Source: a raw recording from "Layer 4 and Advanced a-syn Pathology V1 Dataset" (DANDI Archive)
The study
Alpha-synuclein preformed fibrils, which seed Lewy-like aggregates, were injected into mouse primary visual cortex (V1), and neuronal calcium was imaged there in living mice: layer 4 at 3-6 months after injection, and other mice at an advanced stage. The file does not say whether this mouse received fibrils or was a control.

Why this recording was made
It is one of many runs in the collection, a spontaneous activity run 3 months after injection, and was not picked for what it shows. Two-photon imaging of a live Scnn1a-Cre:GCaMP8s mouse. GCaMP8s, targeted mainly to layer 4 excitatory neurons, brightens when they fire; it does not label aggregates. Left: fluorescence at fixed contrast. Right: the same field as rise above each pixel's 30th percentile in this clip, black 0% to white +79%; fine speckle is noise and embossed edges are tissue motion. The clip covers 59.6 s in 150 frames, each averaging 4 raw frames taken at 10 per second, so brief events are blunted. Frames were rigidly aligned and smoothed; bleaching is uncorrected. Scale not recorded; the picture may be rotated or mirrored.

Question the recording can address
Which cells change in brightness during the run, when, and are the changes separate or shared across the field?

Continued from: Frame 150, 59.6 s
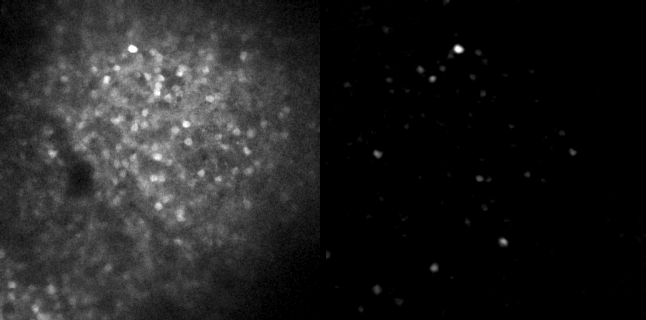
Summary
Layer 4 excitatory neurons normally relay thalamic visual input. When they spike, calcium enters and GCaMP8s brightens, then dims as calcium is cleared. Here a few neurons at a time departed from a fluctuating shared signal. One cell beside the dark gap was active at 0-4 s, probably through repeated spiking; a different cell across the gap fired at 16.4-17.6 s. A lateral-edge neuron rose sharply at 12.8 s, and an upper-edge neuron followed at 16.0 s as the first persisted. A lateral upper-patch neuron peaked at 29.2-30.0 s and faded over about 5 s. After tissue movement at 39.2-41.2 s, five cells remained raised. An upper-edge row was active at 47.6 s and again at 54.4-55.2 s, then separated. At 58.8-59.6 s the upper-edge neuron beside that row was intense again.

The shared signal rose and collapsed repeatedly, often by 10-20% within 0.4 s, so bleaching cannot explain those swings. In many sharp steps bright somata, dim neuropil and the dark gap changed by nearly the same fraction. That favours a change in excitation or light collection over neuropil calcium alone, though population-wide calcium or small depth shifts remain possible.

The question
The movie answers this partly. Scattered neurons changed separately, as the gap-side cell at 0.0 s, the upper-edge and lateral-edge cells at 16.0 s, and the few raised cells at 51.2 and 59.6 s show. Most rises were staggered and outlasted or ignored the shared signal. The upper-edge row is the best sustained case for activity shared by a few cells (47.6-57.6 s), yet its members diverged. At 58.8 s several scattered cells rose within 0.8 s, during movement.

Field-wide changes were also clear, such as the collapses at 4.4, 18.0 and 51.2 s. Their cause is not settled: smeared or pitted somata at 25.6, 39.2 and 58.8 s implicate movement, while the sharp, proportional drops at 4.4 and 58.0 s look more like a light change. They should not be counted as shared firing without a control. Weak firing and exact synchrony are unresolved, and nothing can be assigned to alpha-synuclein.

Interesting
1. The intense neurons at 16.0, 42.0 and 59.6 s occupy the same upper-edge site, which stays at or below its baseline from about 28.8 to 38 s. Probably one neuron alternates between strong bursts and long quiet; the low spell includes many sharp frames, so focus explains it poorly. Longer runs with a static structural label and volumetric imaging would test this.

2. Two adjacent upper-edge neurons were raised together at 47.6, 51.2 and 55.2 s, but one dipped alone at 48.8 s. Shared input or a connection is possible; confidence is low with so few events. Neuropil-corrected, unaveraged traces could be compared with time-shifted controls, then one cell photostimulated while the other is recorded.

3. The haze outlasted visible refocusing at 26.0 and 42.0 s, collapsing 0.4 s later by a similar fraction in bright and dim tissue. A light change or small depth shift may explain this, and lingering neuropil calcium is possible; confidence is low. In mouse V1, GFP that does not sense calcium changes by about 1% at running onset, largely through blood-vessel occlusion (PMC12119086), much less than here. Running and pupil records, a calcium-insensitive label and an excitation-power monitor would separate these.

